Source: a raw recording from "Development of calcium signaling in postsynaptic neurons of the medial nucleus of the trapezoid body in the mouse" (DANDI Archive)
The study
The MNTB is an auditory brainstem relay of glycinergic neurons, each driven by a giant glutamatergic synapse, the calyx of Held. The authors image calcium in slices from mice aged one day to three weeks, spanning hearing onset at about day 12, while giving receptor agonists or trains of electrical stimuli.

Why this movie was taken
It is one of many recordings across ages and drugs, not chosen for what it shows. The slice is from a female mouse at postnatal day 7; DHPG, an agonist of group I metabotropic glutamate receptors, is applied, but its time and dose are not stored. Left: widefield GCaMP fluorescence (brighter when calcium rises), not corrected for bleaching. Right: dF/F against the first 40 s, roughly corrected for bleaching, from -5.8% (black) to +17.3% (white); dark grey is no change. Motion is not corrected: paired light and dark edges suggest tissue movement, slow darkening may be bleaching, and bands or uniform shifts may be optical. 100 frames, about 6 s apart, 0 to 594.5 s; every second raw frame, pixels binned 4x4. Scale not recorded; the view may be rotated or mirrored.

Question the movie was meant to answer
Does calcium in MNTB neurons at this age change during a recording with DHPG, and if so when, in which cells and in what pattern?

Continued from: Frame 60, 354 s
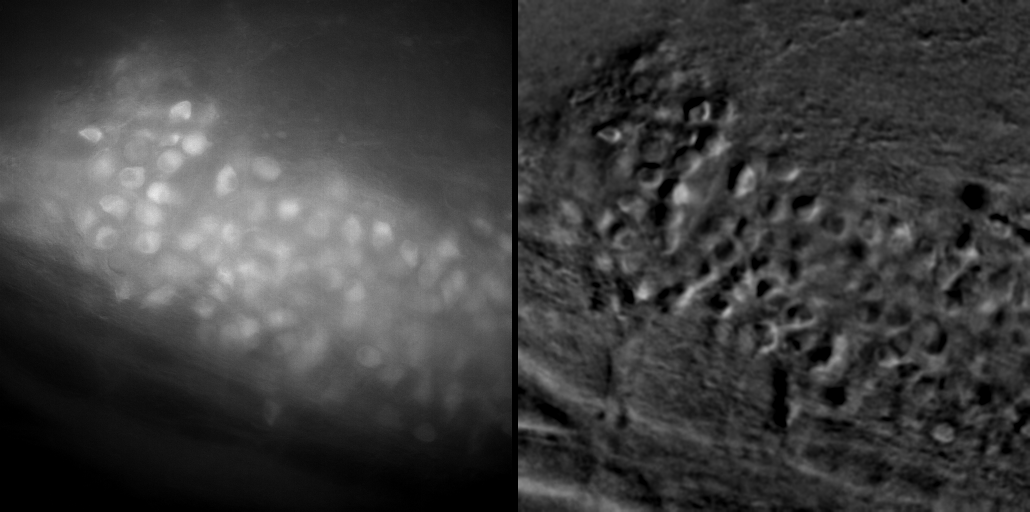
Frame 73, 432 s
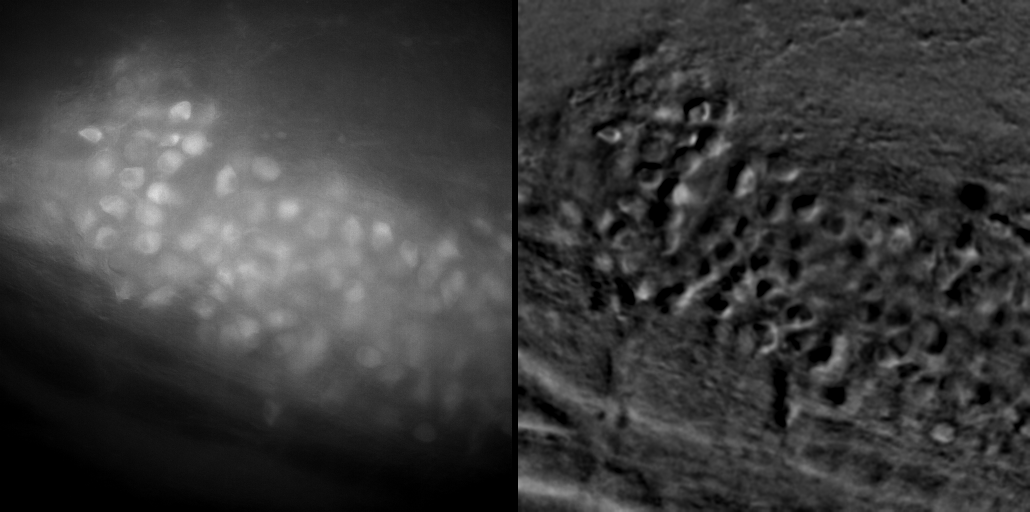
The MNTB principal neurons still show no calcium rise from 354 to 432 s: no soma starts a peak, plateau or oscillation, so a shared DHPG response remains undetected more than seven minutes in. The cell band fades as a whole, its middle losing about 6% of its light, and nearly every soma keeps its contrast with the neuropil around it to within 1%. A fall in somatic calcium would dim the somata more than the tissue between them, so bleaching is the likelier cause; the dark patches on dF/F, including one beside the upper-band soma, come largely from earlier slice movement.

The neuron at the sparse-end margin remains a solid dark disc, now more than 150 s after its loss became distinct, which further favours GCaMP leakage without proving it. The small edge soma stays brighter than its surroundings, with no new change.

At 426 s the two stripes brighten again, nucleus and dim tissue within each rising by a similar fraction while the middle does not, which probably reflects illumination or exposure rather than drug arrival.

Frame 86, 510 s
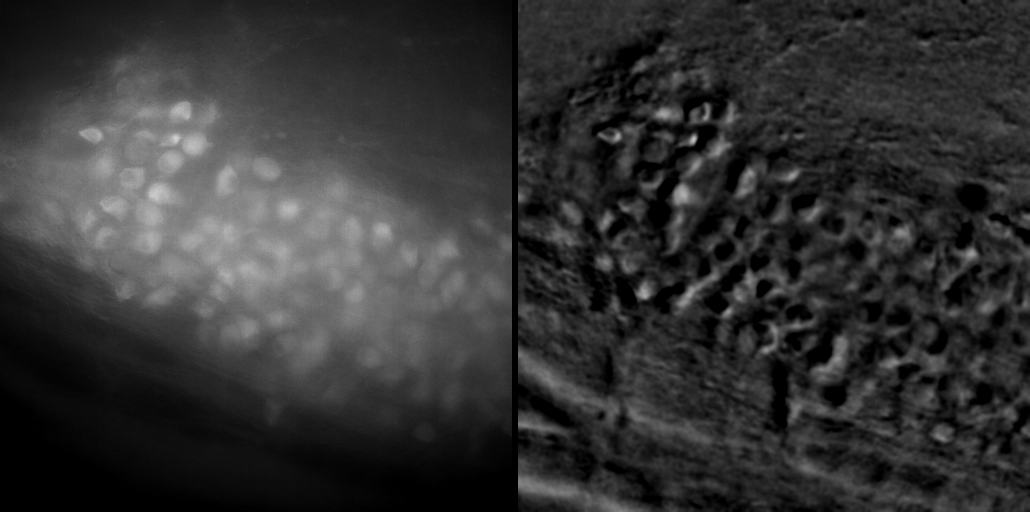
The MNTB principal neurons still show no calcium rise from 432 to 510 s. No soma begins a peak, plateau or oscillation, so a shared DHPG response remains undetected after more than eight minutes. Most somata hold their contrast with the neuropil, but roughly one in six loses more than 1%, mostly away from the narrow end, while a few at the narrow end gain.

A real calcium fall is worth considering. At the calyx of Held, other work shows that activating postsynaptic mGluRs leads the principal neuron to release endocannabinoids, which act on presynaptic CB1 receptors to reduce glutamate release (reviewed in PMC7574661). Losing spontaneous input that way could lower somatic calcium, but here the decline has no clear onset and runs opposite ways at the two ends, so a slow tilt or focus drift with bleaching is more likely.

The neuron at the sparse-end margin stays dark, now about four minutes after its loss, which keeps GCaMP leakage the favoured explanation. The small edge soma remains brighter than its surroundings and dims only as they do, so that dimming is probably bleaching rather than its own calcium clearance.

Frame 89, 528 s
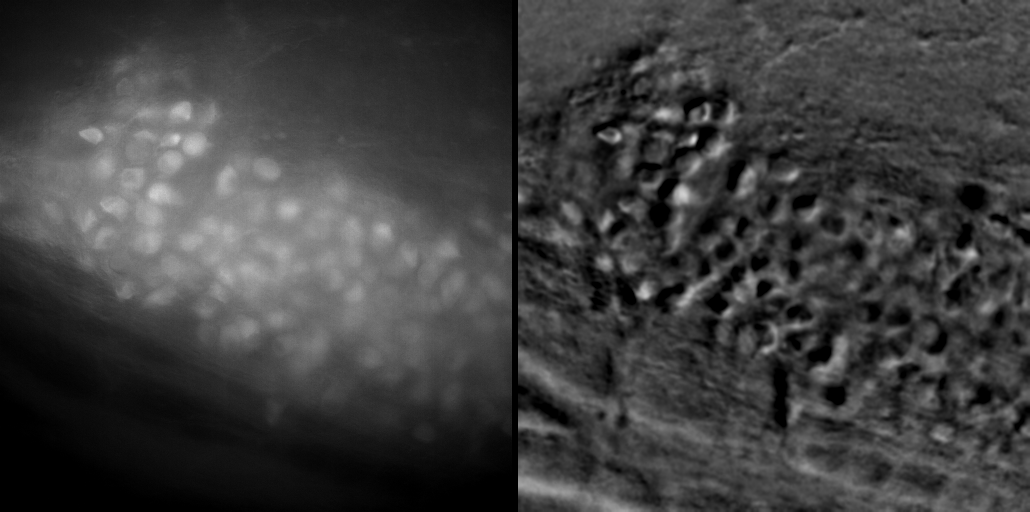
The MNTB principal neurons show no convincing calcium signal from 510 to 528 s, but the narrow end of the nucleus changes focus. About a dozen somata, mostly there, gain 1 to 2% against their surroundings, largely between 522 and 528 s, as the slice shifts slightly and cell outlines at that end sharpen. Store release or calcium entry in a local group could also brighten several cells together, but it would not sharpen their outlines, so movement in depth is the better explanation. No soma shows a separate peak or oscillation, and a shared DHPG response is still undetected close to nine minutes in.

Elsewhere many somata have dark centres with lighter surroundings. Defocus would produce that by spreading somatic GCaMP light into the neuropil, though a modest fall in resting calcium cannot be excluded.

The neuron at the sparse-end margin remains a solid dark disc, so GCaMP leakage stays favoured. The small edge soma, at the sharpening end, stands out slightly more.

From 510 to 522 s light rises by about 1 to 3% over most of the nucleus and its surroundings alike, without the somata rising above the neuropil around them, which fits a change in illumination.

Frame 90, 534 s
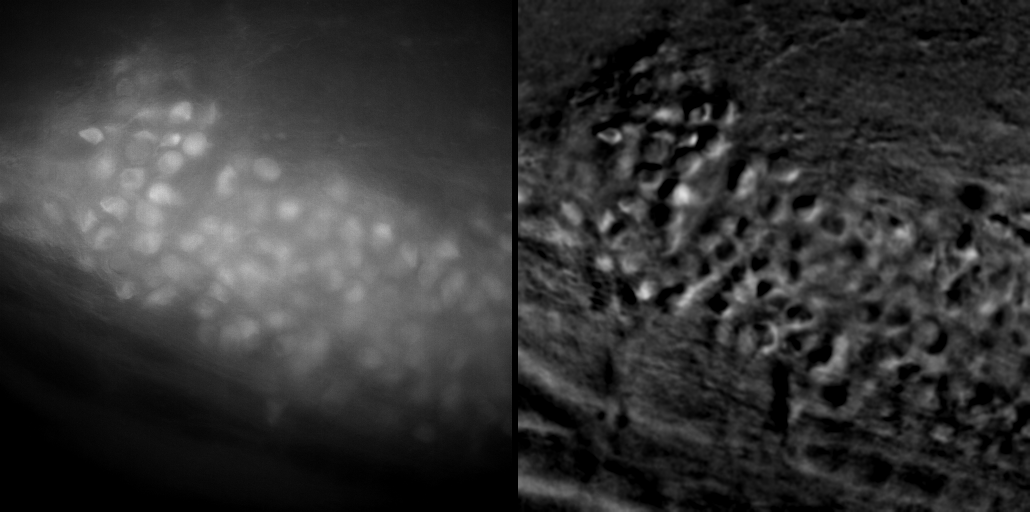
The MNTB principal neurons did not visibly change their calcium between 528 and 534 s. Almost all somata, dark or bright, keep their contrast with the neuropil to within 1%, so a shared DHPG response is still undetected with about a minute left. A store-release transient could begin within one 6 s step, but it would lift individual somata, and none rises.

The two stripes darken, somata at the nucleus's upper end by about 6% and the dim tissue level with them by about 5%, while the middle of the nucleus does not. Fine fibre-like texture survives and no separate cells or processes fade, so flickering illumination or exposure remains more likely than calcium clearance.

The neuron at the sparse-end margin stays dark across its whole body, which keeps GCaMP leakage favoured over a lasting calcium fall. The small edge soma remains slightly bright, but sustained calcium there is still unproven given the accumulated tissue shift.

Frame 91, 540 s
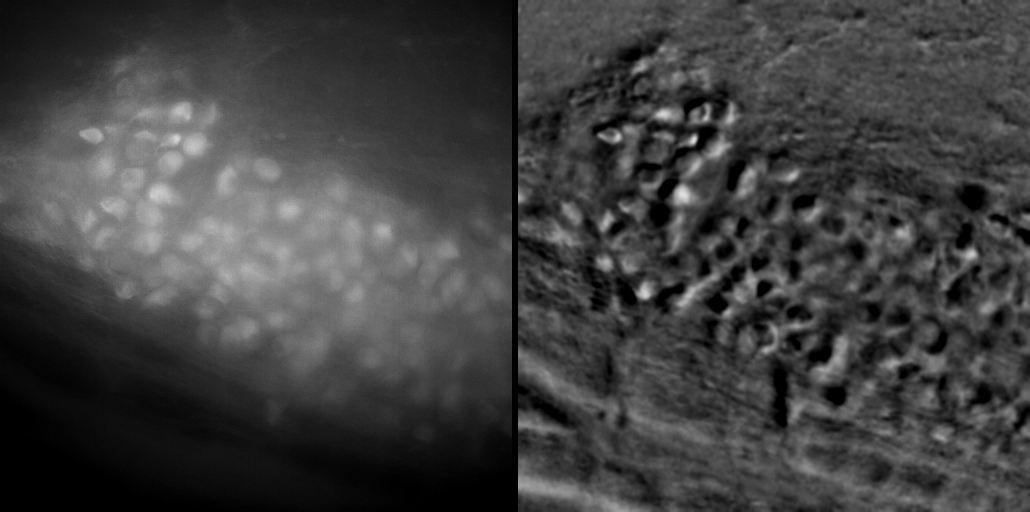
The MNTB principal neurons hold the same calcium pattern from 534 to 540 s. Each dark or bright soma keeps its shape and its contrast with the neuropil to within about 1%, and none begins a peak or oscillation, so a shared DHPG response is still undetected with less than a minute left.

The two stripes brighten within one 6 s step, undoing the fall at 534 s. Somata at the nucleus's upper end gain about as large a fraction, 6 to 7%, as the dim tissue level with them, while cells in the middle of the nucleus do not change. Neuronal, glial or axonal calcium would pick out separate cells or fibres rather than everything within a flat border, so flickering illumination or exposure remains the likelier cause.

The neuron at the sparse-end margin stays a solid dark disc. More than four minutes without recovery fits GCaMP leakage best, though a lasting calcium fall is not ruled out. The small edge soma is still slightly bright, without any new sign that its calcium is changing.

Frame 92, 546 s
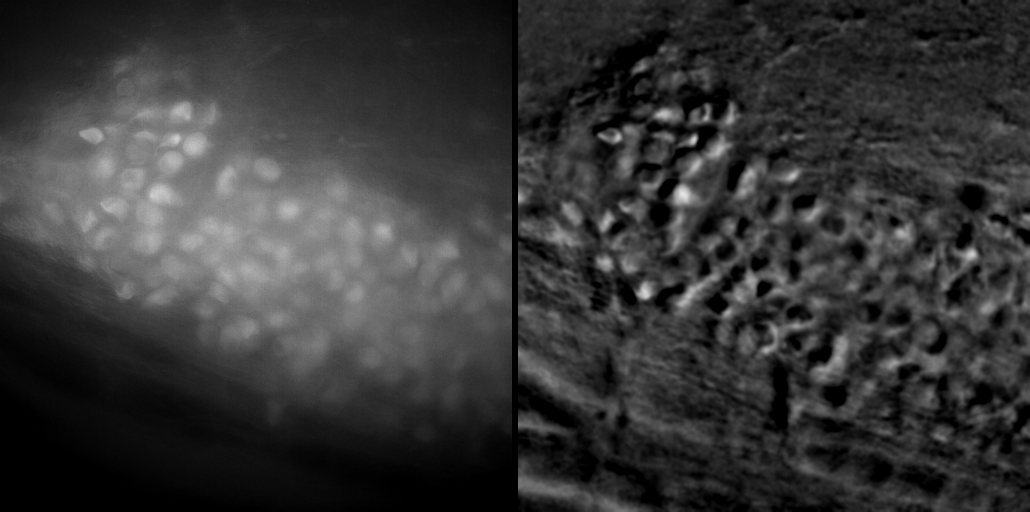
The MNTB principal neurons show no visible calcium change from 540 to 546 s. Each soma keeps its shape and its contrast with the neuropil, including the dark cells and the crescent-edged ones that mark accumulated slice shift. None begins a peak, plateau or oscillation, so a shared DHPG response remains undetected with under a minute left.

The two stripes darken within this one step, reversing the rise at 540 s. GCaMP-rich somata inside the upper one dim by about 5%, as the weakly fluorescent tissue beside them does, while the middle of the nucleus barely changes. Cells clearing calcium would fade one by one and not along camera rows, so flickering illumination or exposure remains more likely.

The neuron at the sparse-end margin stays uniformly dark, so GCaMP leakage remains favoured but unproven. The small edge soma is still slightly bright, with no new sign of calcium entry or clearance.

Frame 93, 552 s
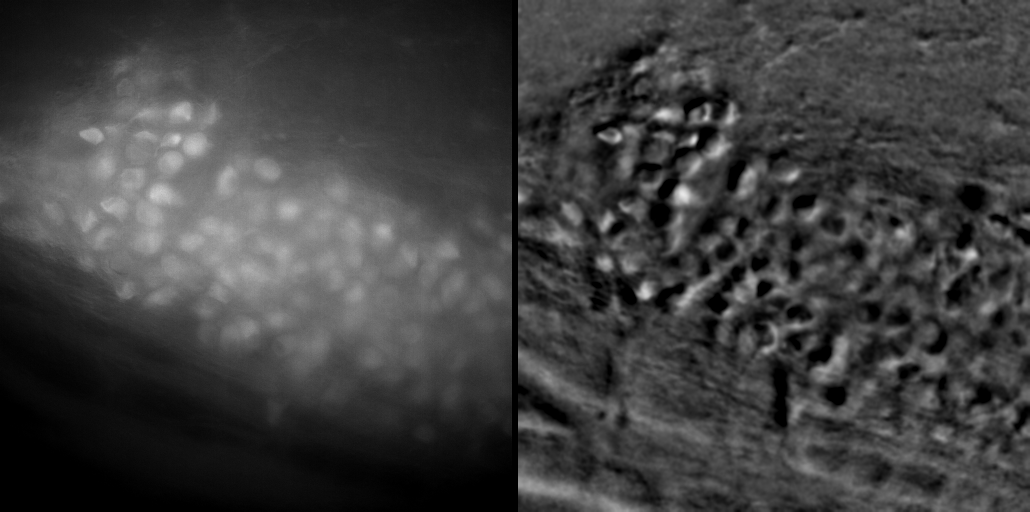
The MNTB principal neurons did not visibly change their calcium between 546 and 552 s. Every dark soma, bright crescent and paired edge in the cell band keeps its shape and contrast, and no neuron begins a peak, plateau or oscillation. With about 40 s left, a shared DHPG response is still undetected, although a weak or very brief one could escape widefield GCaMP at this sampling rate.

The two stripes brighten again, undoing most of the fall at 546 s, by 4 to 5% in the somata and dim tissue of the nucleus's upper end, while its middle stays level. Calcium in neurons, glia or axons would have to rise and clear in step along flat borders without picking out single cells or fibres, so flickering illumination or exposure remains the likelier cause.

The neuron at the sparse-end margin stays a solid dark disc, leaving GCaMP leakage favoured but unproven. The small edge soma remains slightly bright, with no new sign of calcium entry or clearance.

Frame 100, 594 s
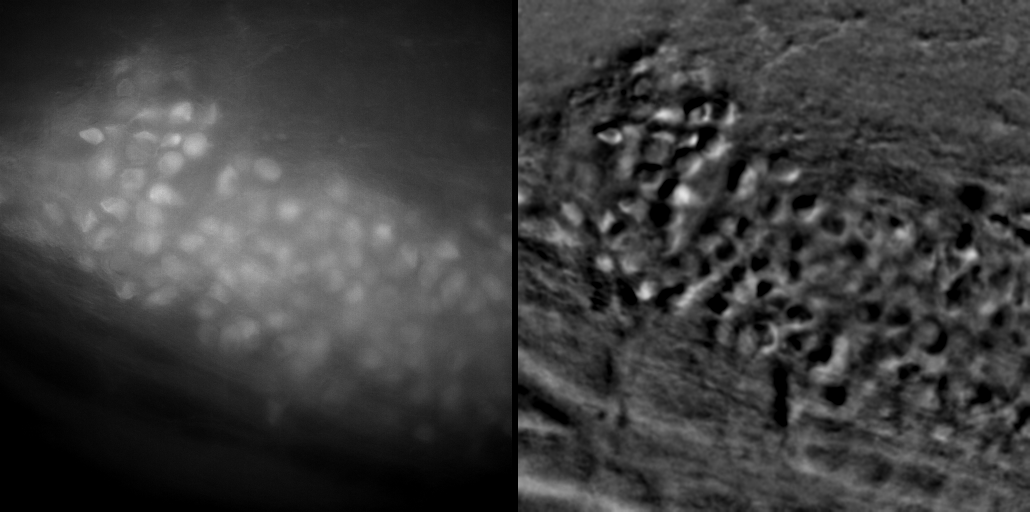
The MNTB principal neurons end the recording as they have been for minutes: from 552 to 594 s no soma starts a separate peak, plateau or oscillation, and the dark and bright cells keep their shapes. The two stripes only flicker, so they add no evidence of neuronal, glial or axonal calcium.

Over the whole movie, calcium rose convincingly in one neuron, at 18 to 36 s, and possibly in another, from about 96 to 138 s, which fits spontaneous activity at least as well as DHPG. No shared mGluR response appeared, even while diffuse added light between about 140 and 310 s may have marked the drug solution over the slice. This does not show that the receptors are absent. DHPG may have been too dilute, the stores may have been poorly filled, or a steady response present during the first 40 s would be hidden by the baseline.

The neuron at the sparse-end margin never recovers. It kept a crisp outline while it faded over about 40 s and left almost no light above its surroundings, which fits a failing membrane losing GCaMP better than a cell sinking out of focus.

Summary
MNTB principal neurons are glycinergic relay cells, each normally driven by a calyx of Held. Their calcium rises when spikes open voltage-gated channels or when Gq-coupled mGluR1/5, the target of DHPG, releases stores and promotes entry.

Here most neurons stayed near rest. One soma deep in the cell band rose from 18 s, peaked at about 36 s some 3 to 5% above its surroundings, and declined over the following two to three minutes. Another, in the sparser part, ramped up from about 96 to 138 s and then stayed about 5% bright to the end, so a change in position or focus is as likely as calcium. The small edge soma brightened gradually all through, as its end of the nucleus came into focus. A sparse-end margin neuron lost its fluorescence between about 246 and 290 s and never recovered.

Diffuse light rose over the middle of the nucleus from about 138 to 160 s and drained away after about 310 s. It added similar light to bright somata and dim tissue, so it is not somatic calcium. Separate on-off flicker follows camera rows, changes cells and background by the same fraction, and is probably illumination or exposure.

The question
The movie answers partly. Calcium rose in one neuron at 18-36 s and possibly in one other, from about 96 to 138 s. These cells were scattered and unsynchronised, which fits spontaneous activity at least as well as DHPG. No shared peak, plateau or oscillation appears: among 87 soma-like spots followed, the typical contrast with the surroundings stayed within 1% throughout.

The drug's time and dose are not recorded, but the diffuse light may hint at the time. It follows a slice jolt at 114 s and fades soon after another at 300 s, and four other DHPG recordings in the set show a similar lift, starting at about 130 to 160 s. In one of them, at postnatal day 21 and with uncertain drug identity, at least three somata rise 3 to 7% soon after it. If the light marks drug solution, DHPG was present from roughly 140 to 310 s without a visible somatic response at this age; the two other P7 recordings examined show none either. A weak response could be masked by movement and the added light, so mGluRs need not be absent or inactive.

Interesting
Two margin neurons lose fluorescence differently. One fades smoothly from about 36 s, to half by 200 s and a fifth by the end; the other empties within about 40 s, with a crisp outline. The abrupt one probably lost GCaMP through a failing membrane (moderate confidence); slow leak or focus drift could explain the gradual one (low confidence). Z-stacks with propidium iodide would help separate them.

The narrow end and the rest of the nucleus diverge. Somata at the narrow end sharpen steadily, with steps near 312 and 525 s, while many elsewhere lose contrast. Swelling or tilting of the slice is most likely (moderate confidence). A tonotopic difference in resting calcium is possible but speculative. Refocused stacks with a calcium-insensitive red marker and known slice orientation would test this.

The early rise lasts over a minute in a single neuron. It suggests sustained firing, store release or prolonged entry without network recruitment (moderate confidence that it is real, low for its source). Faster imaging of untreated slices, with tetrodotoxin, glutamate-receptor blockers and store depletion tested separately, could identify the source. Recording a cell-free field during the solution change would test whether the diffuse light comes from the solution.

